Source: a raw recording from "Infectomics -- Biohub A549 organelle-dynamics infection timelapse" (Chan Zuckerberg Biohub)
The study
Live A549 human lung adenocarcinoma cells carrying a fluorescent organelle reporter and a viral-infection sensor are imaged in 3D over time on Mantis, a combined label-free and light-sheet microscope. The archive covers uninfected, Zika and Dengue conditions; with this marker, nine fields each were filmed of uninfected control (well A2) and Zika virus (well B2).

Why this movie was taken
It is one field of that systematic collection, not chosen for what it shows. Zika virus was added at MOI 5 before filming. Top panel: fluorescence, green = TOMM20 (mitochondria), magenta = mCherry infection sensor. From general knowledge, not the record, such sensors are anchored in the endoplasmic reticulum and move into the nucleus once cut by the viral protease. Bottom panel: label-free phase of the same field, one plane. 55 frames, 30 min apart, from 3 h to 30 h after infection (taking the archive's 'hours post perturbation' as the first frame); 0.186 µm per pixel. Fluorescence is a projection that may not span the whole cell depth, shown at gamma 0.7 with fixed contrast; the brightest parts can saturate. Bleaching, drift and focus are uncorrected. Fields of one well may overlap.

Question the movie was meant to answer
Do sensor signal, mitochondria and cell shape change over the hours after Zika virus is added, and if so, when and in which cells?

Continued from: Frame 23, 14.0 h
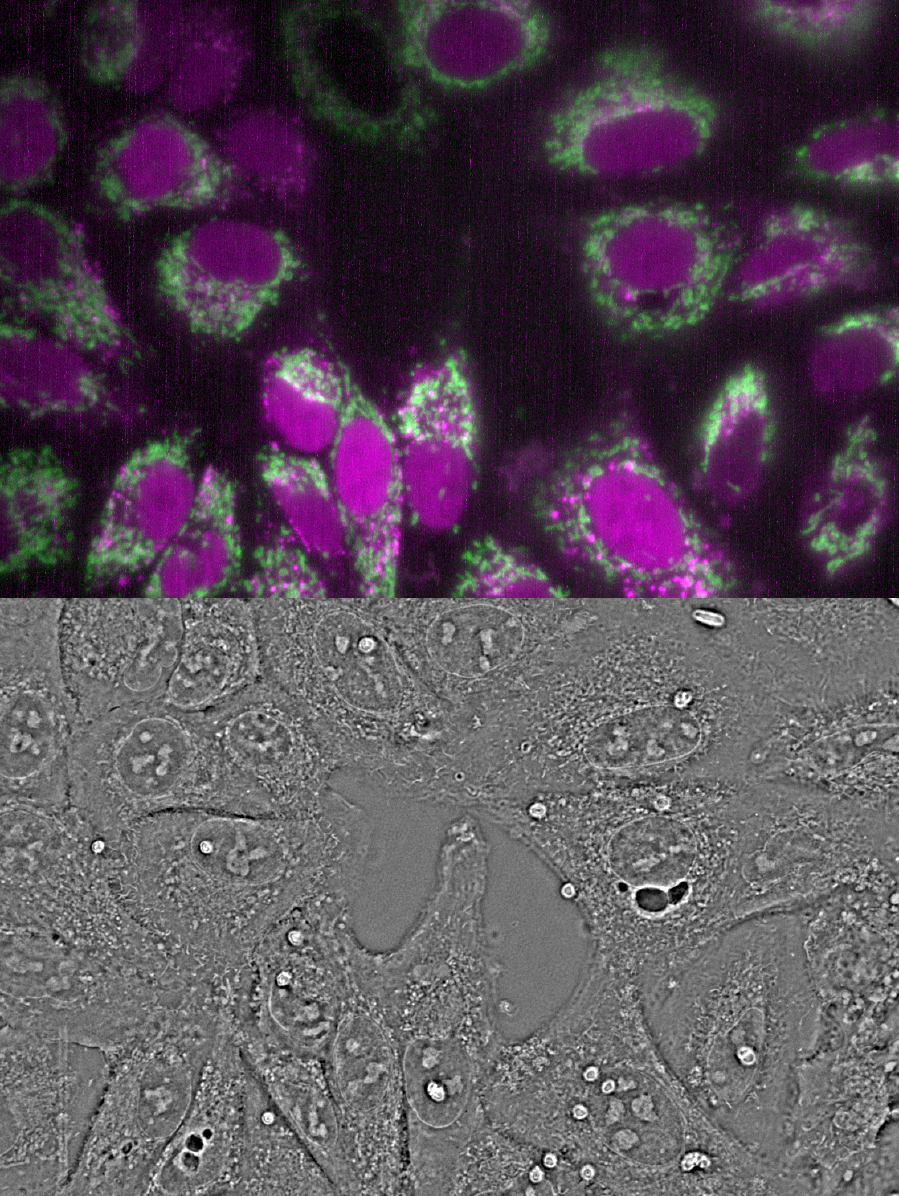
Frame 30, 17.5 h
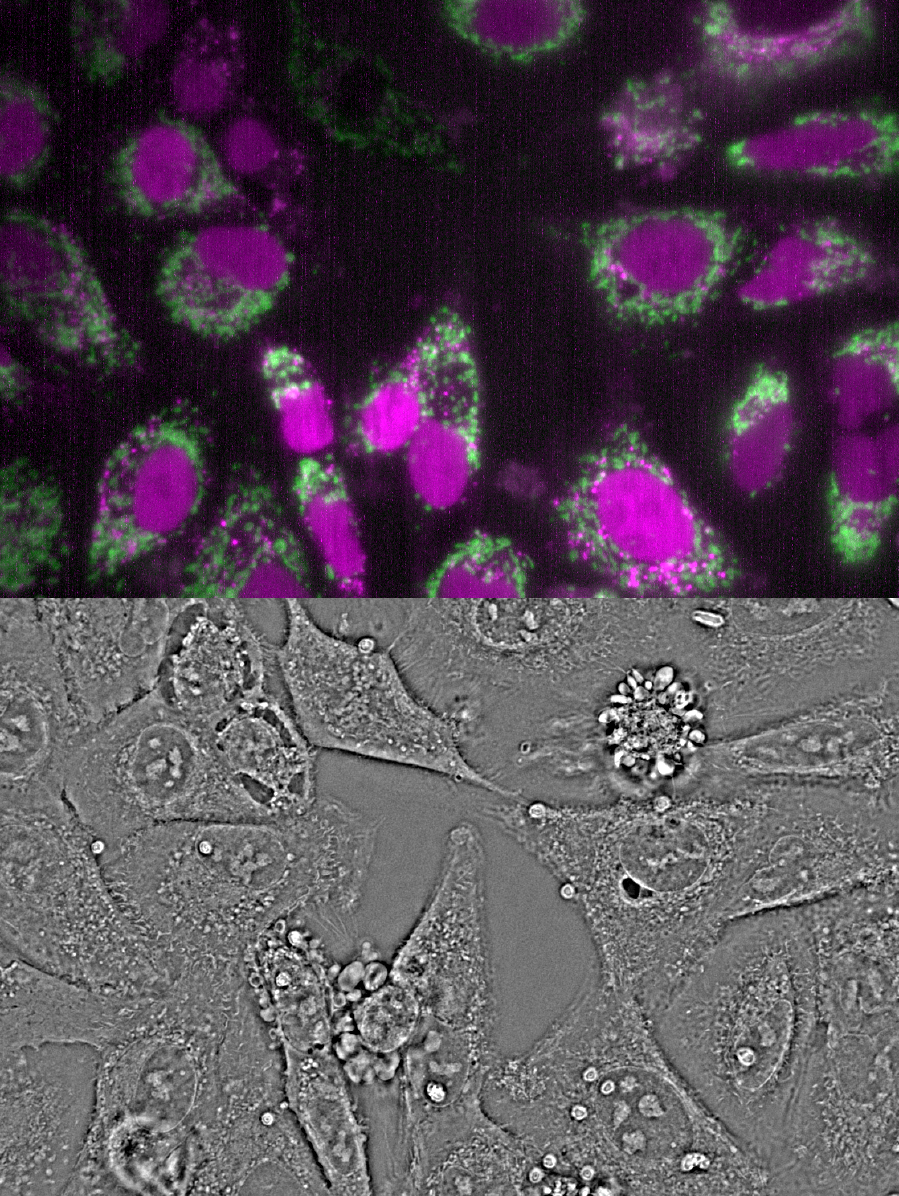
Several cells are now dying, the first clear damage in this field. The lower-left cell with small vacuoles pulled in by 14.5 h and was a cluster of blebs by 15.0 h. The upper-right cell left of the elongated cell was still spread at 15.0 h; by 15.5 h it was ringed by blebs and retraction fibres with its nuclear mCherry still distinct, and by 16.0 h that nuclear signal had mostly gone. It has stayed a blebbing ball for two hours without dividing, so this is not mitosis. The elongated cell by the gap, the one that was blebbed and recovered early on, collapsed into large blebs between 17.0 and 17.5 h. This resembles apoptosis, in which actomyosin contraction drives blebbing; Zika is a likely cause, but no death marker confirms either.

The upper spindle-cell daughter and two upper-left cells have shrunk from their neighbours. The daughter's nucleus shrank as it brightened, so condensation may add to any sensor cleavage. The large cell, although its nuclear mCherry is strong, stays spread, so sensor level alone does not predict death. The migrating cell's mitochondria have become scattered dots, suggesting fragmentation.

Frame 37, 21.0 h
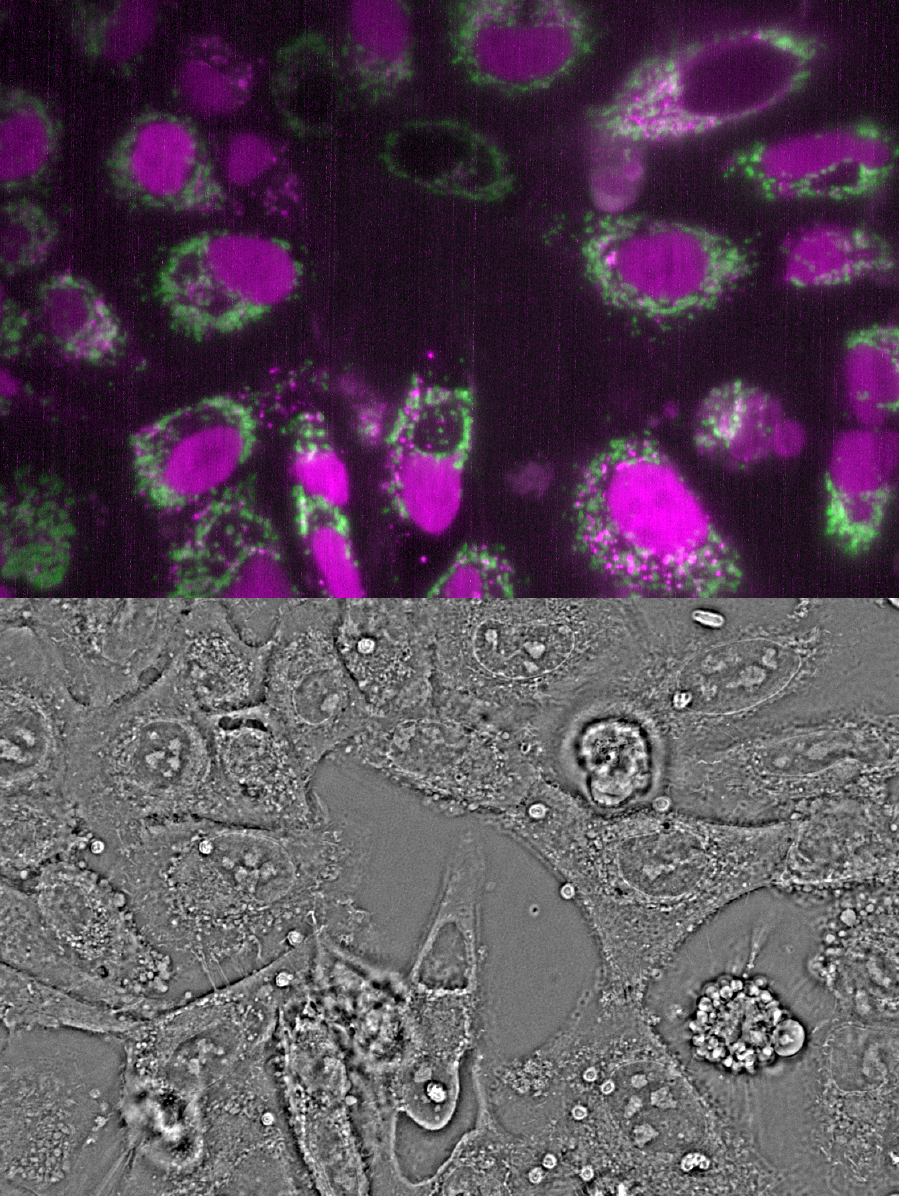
Death and division now run side by side. The cell right of the large cell was still spread at 20.0 h, pulled in by 20.5 h and was a ball of blebs by 21.0 h, its mCherry no longer confined to a clear nucleus. The collapsed elongated cell showed a small, intense mCherry body at 18.0 h, probably its condensed nucleus, and lost it by 18.5 h. Nuclear breakdown followed by leakage fits late apoptosis or secondary necrosis, and its remnant has since faded.

Meanwhile the sensor-poor cell above the gap was pinching in two at 18.0 h, and its daughters keep dark nuclei. The far-left cell drew in by 20.0 h and probably divided by 21.0 h.

At upper right, a cell rich in cytoplasmic sensor keeps a nucleus dimmer than its cytoplasm, at about 0.6-0.7 of it, while its neighbours' nuclei outshine theirs. That argues against leakage in every expressing cell and suggests little cleavage there, so infection is probably uneven.

In the migrating cell, mitochondria now ring a rounded, TOMM20-poor zone of granular cytoplasm pressed against the nucleus. In other A549 work, Zika replication vesicles and altered ER gather on one side of the nucleus as infection proceeds [PMC13288479]; such a mass could exclude mitochondria here, though nothing in this movie marks it. A separate phase-clear space in the thin process ahead could be a vacuole or a hole.

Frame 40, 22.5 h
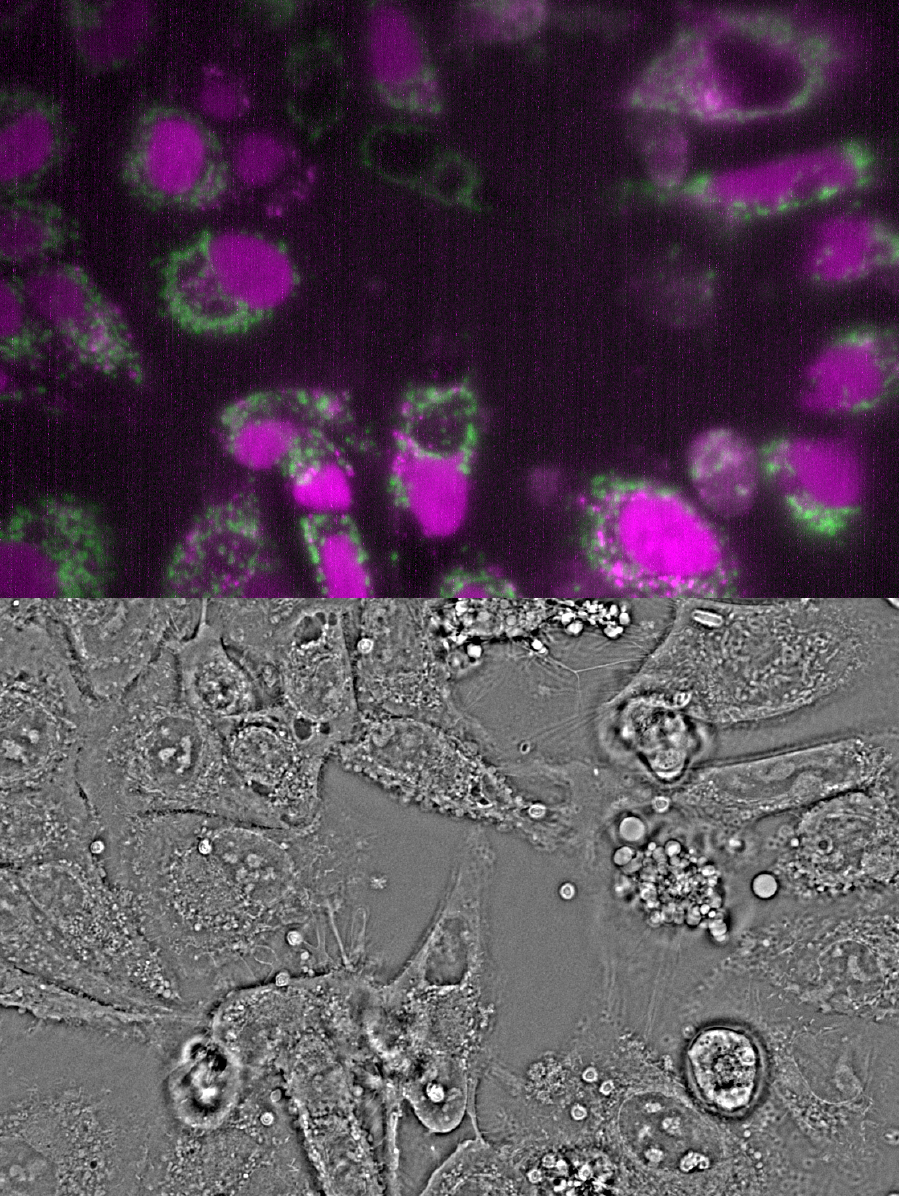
Death is spreading to more cells, and the vacuolated cell at the gap has now collapsed. Its broad lower arm narrowed to fine strands by 22.0 h, suggesting lost adhesion or contraction before the body failed, and by 22.5 h it was a cluster of blebs. Its nuclear mCherry and TOMM20 fell to a faint haze, which fits membrane rupture and leakage, though a cell rounding up out of the imaged depth could dim too. The top-edge cell with mCherry in its nucleus blebbed earlier, by 21.5 h.

The dying cell right of the large cell exchanged its blebs for a smooth, round outline by 22.5 h, probably by swelling, as in secondary necrosis.

The large cell, with the brightest nucleus, remains spread, so sensor level still does not order the deaths. The sensor-rich upper-right cell has lost its nuclear outline and nucleoli since 22.0 h, and thread-like texture fills the place of its nucleus, so it is probably entering mitosis; that central zone stays darker in mCherry than the cytoplasm. One sensor-poor daughter contracted as the vacuolated neighbour collapsed, perhaps through lost support, so its shrinkage alone does not show infection.

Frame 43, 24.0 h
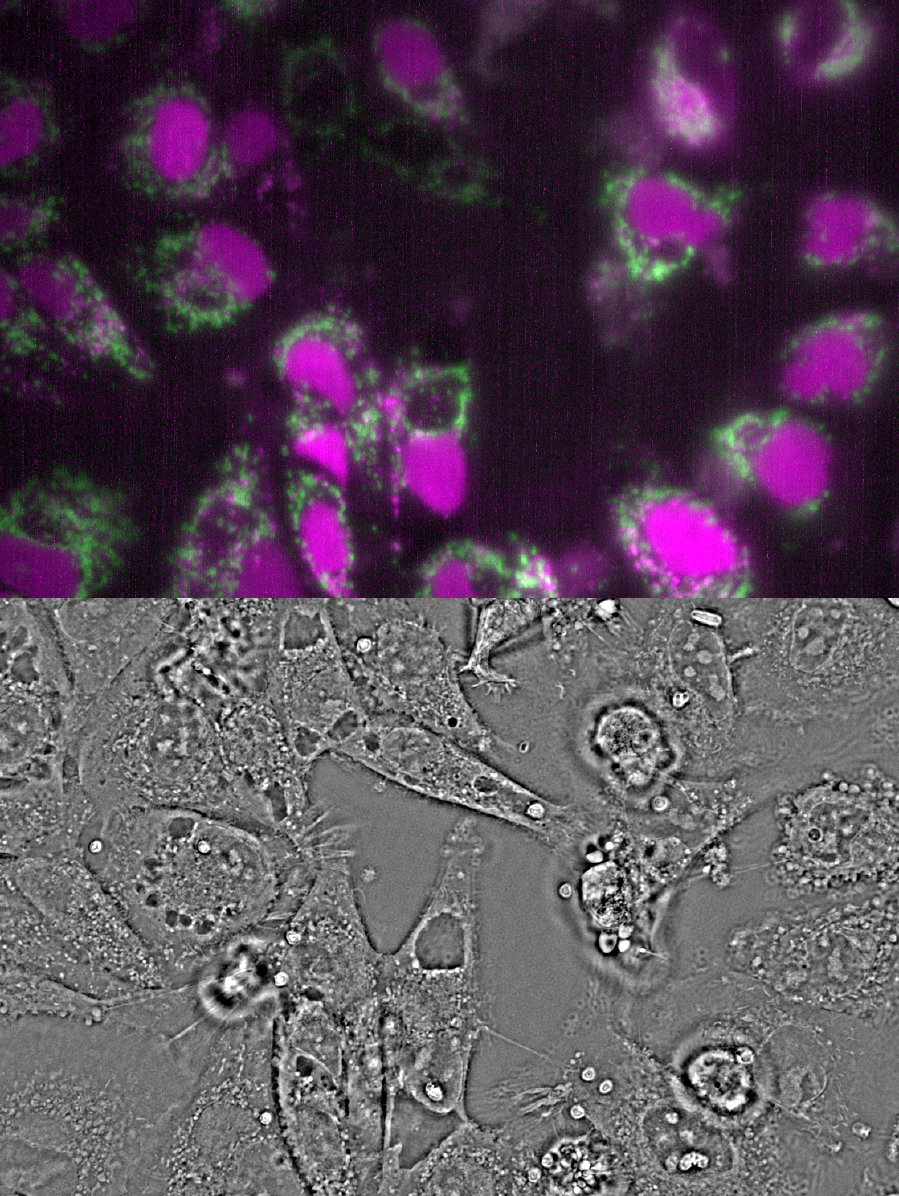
Death, shape change and division are still going on together, with vacuolation now reaching another cell. The small upper-left cell became a ball of blebs by 23.0 h, its nuclear mCherry fading as it did so, repeating the collapse and apparent leakage seen in earlier deaths. The broad cell left of the gap developed several clear perinuclear vacuoles between 23.5 and 24.0 h, while its nuclear mCherry stayed roughly steady. Vacuolation here therefore does not simply track sensor cleavage. Zika drives ER-derived vacuolation in other cells [PMC6971992], so ER swelling is possible.

The cytoplasmic-sensor-rich upper-right cell has divided. At 23.0 h two rounded cells were still joined by a thin bridge, without nuclear outlines; by 23.5 h each had a nucleus with nucleoli again and a short remnant lay between them. Below them, the elongated cell shortened toward the gap with TOMM20 still bright around its nucleus, so this is not yet death. A right-edge cell has begun to bleb.

In the migrating cell, faint mitochondrial dots are scattered across the rounded TOMM20-poor zone beside the nucleus, so that zone is cytoplasm that thins out mitochondria, not a hole.

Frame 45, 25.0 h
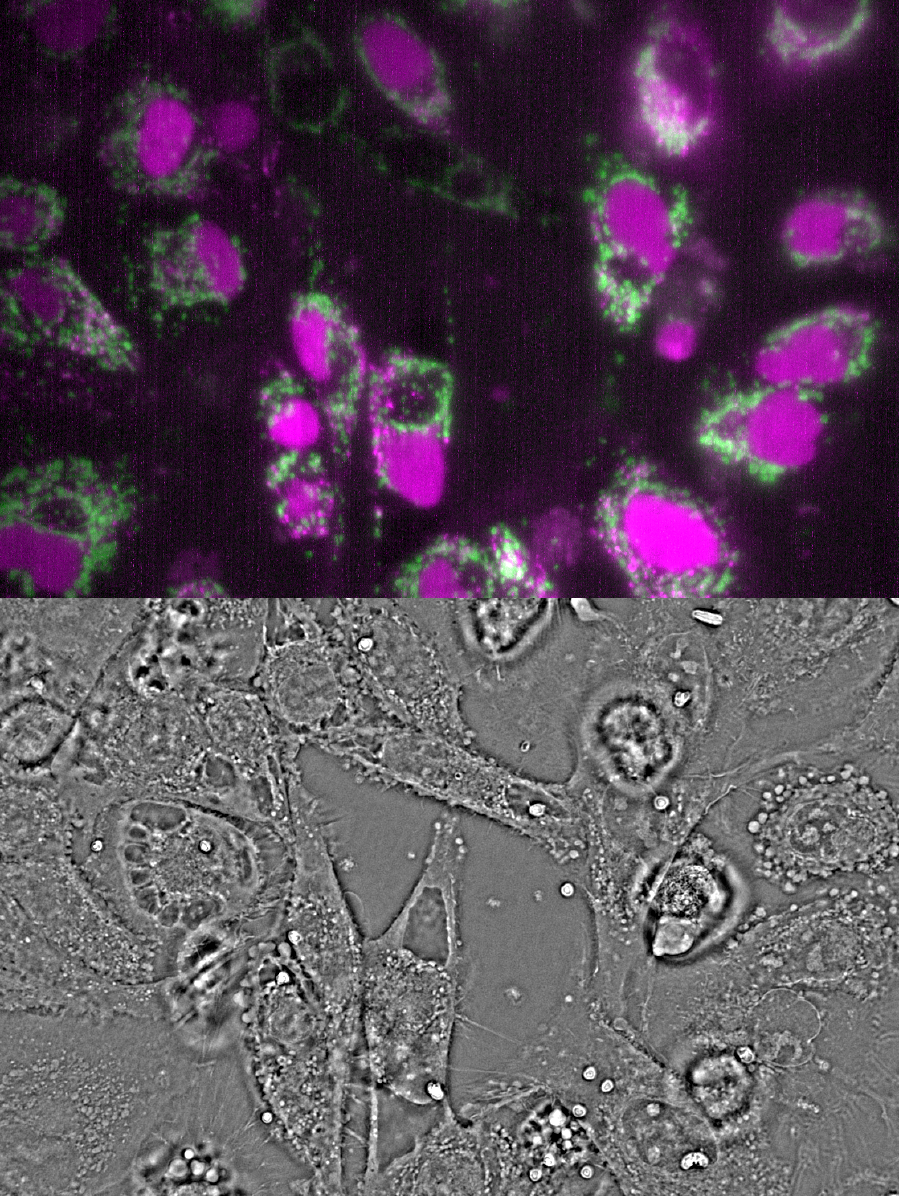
More cells are failing, and vacuolation is advancing to the left of the gap. There, the broad cell's separate vacuoles have enlarged into a nearly complete ring around its nucleus, divided by thin strands of cytoplasm. Its mitochondria have drawn inward, while the nucleus keeps its mCherry. Zika-driven ER swelling remains a guess.

The broad cell at the lower edge was still spread at 24.5 h; by 25.0 h it had become a cluster of blebs trailing retraction fibres, its nuclear mCherry almost gone. Near the spindle cells, one nucleus rounded while the one below dimmed and broke into patches, perhaps dying.

Right of the gap, the elongated cell has extended into space left by the collapsed vacuolated cell. The remnant beside it now bears a smooth, round bleb filled with intense mCherry, probably freed sensor held behind intact membrane, although a nuclear fragment inside is possible.

In the migrating cell, the mitochondrial ring still encloses granular cytoplasm between the nucleus and the phase-clear space. Remodelled ER could exclude mitochondria there, while the clear space ahead could be a hole or a vacuole.

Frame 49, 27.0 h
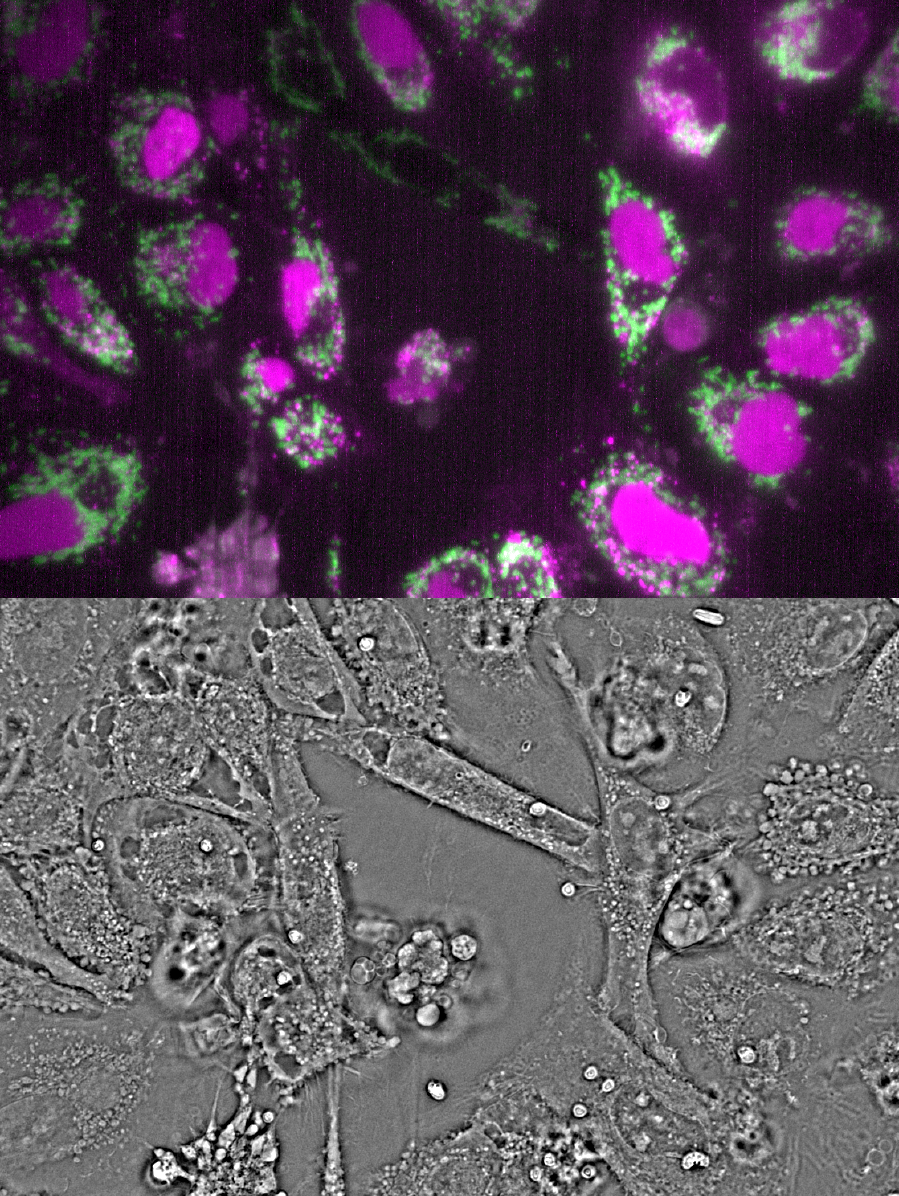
The migrating cell in the gap has died, and its collapse was abrupt. It was still anchored at 26.5 h with an intact, mCherry-bright nucleus, although small TOMM20 dots replaced its mitochondrial threads hours ago. By 27.0 h it was a detached-looking ball of blebs. Sudden contraction and loss of adhesion, as in apoptosis, probably drove this. Its mCherry became dim and patchy, suggesting nuclear breakdown and leakage, though rounding above the imaged depth could contribute. The collapse leaves the clear space unexplained.

Near the spindle cells, the lower cell compacted into a sphere of mitochondrial dots and lost its nuclear mCherry by 26.5 h; its neighbour's nucleus shrank but stayed bright. In the remnant right of the gap, the mCherry-filled bleb became larger and paler by 27.0 h, consistent with swelling that dilutes the sensor inside it, or with leakage.

The broad cell's vacuole ring has partly flattened while the cell stays spread, so vacuolation does not lead promptly to death. The large, brightest-nucleus cell also survives, as do the sensor-poor daughters.

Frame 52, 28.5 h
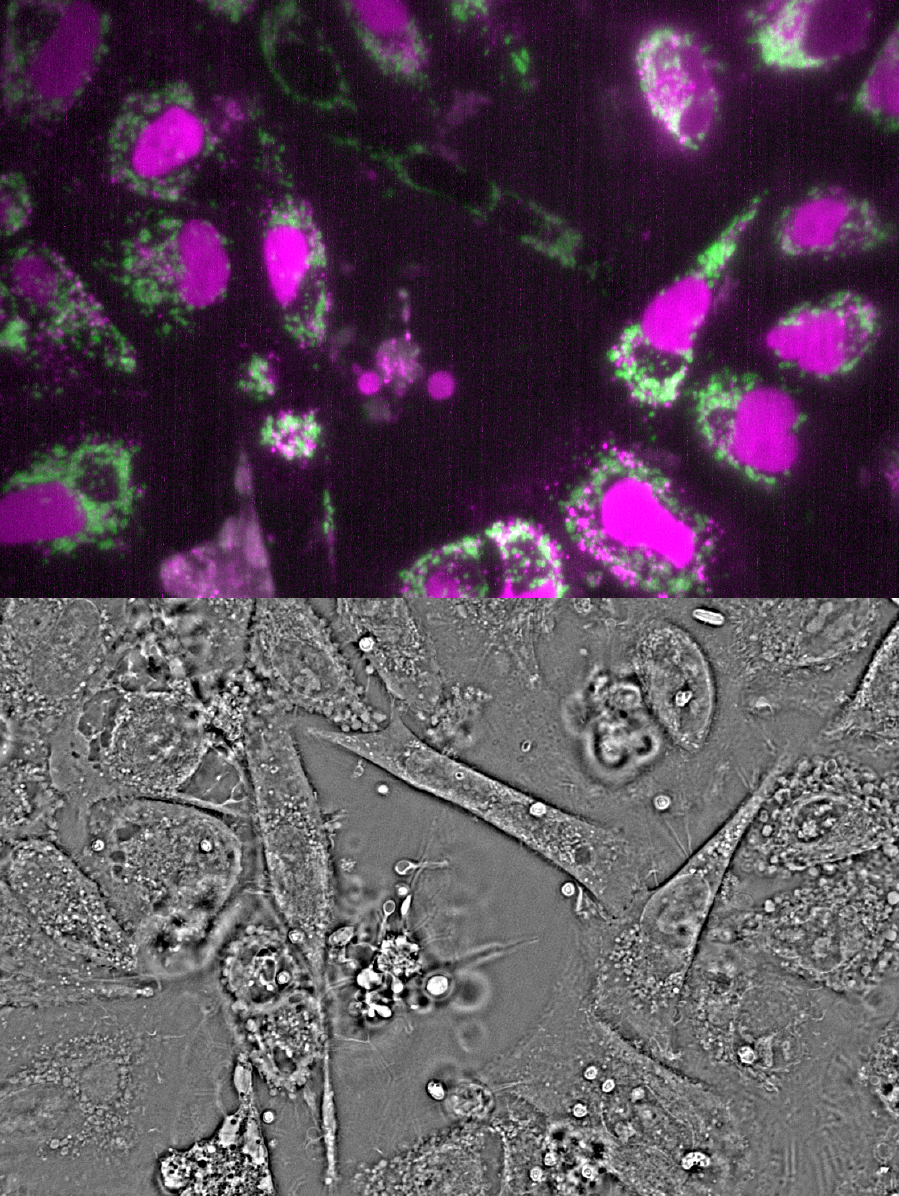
The dying cells are now breaking apart, while survivors keep changing shape. The former migrating cell has disintegrated further: from 27.5 h its mCherry gathered into small, smooth round bodies around a dimming, TOMM20-poor core, with beaded strands by 28.5 h. These are probably membrane-bound blebs or apoptotic bodies holding leaked sensor, though nuclear fragments are possible. Near the spindle cells, the shrunken bright nucleus lost its mCherry from view between 27.5 and 28.0 h, as the cell rounded into a blebbed ball. Leakage is possible, but so is movement of the nucleus out of the imaged depth; its TOMM20 dots persist.

Right of the gap, the vacuolated cell's remnant had left by 27.5 h. The elongated cell beside it broadened, then swung into a taut spindle. Its nucleus became brighter, from cleavage or from compaction.

The left upper-right daughter contracted to a smooth oval. Its sensor and mitochondria now lie over much of the cell, so its nucleus can no longer be judged, while its sister's nucleus stays darker than its cytoplasm. A clear window opened and closed in a sensor-poor daughter, so such spaces need not mark infection.

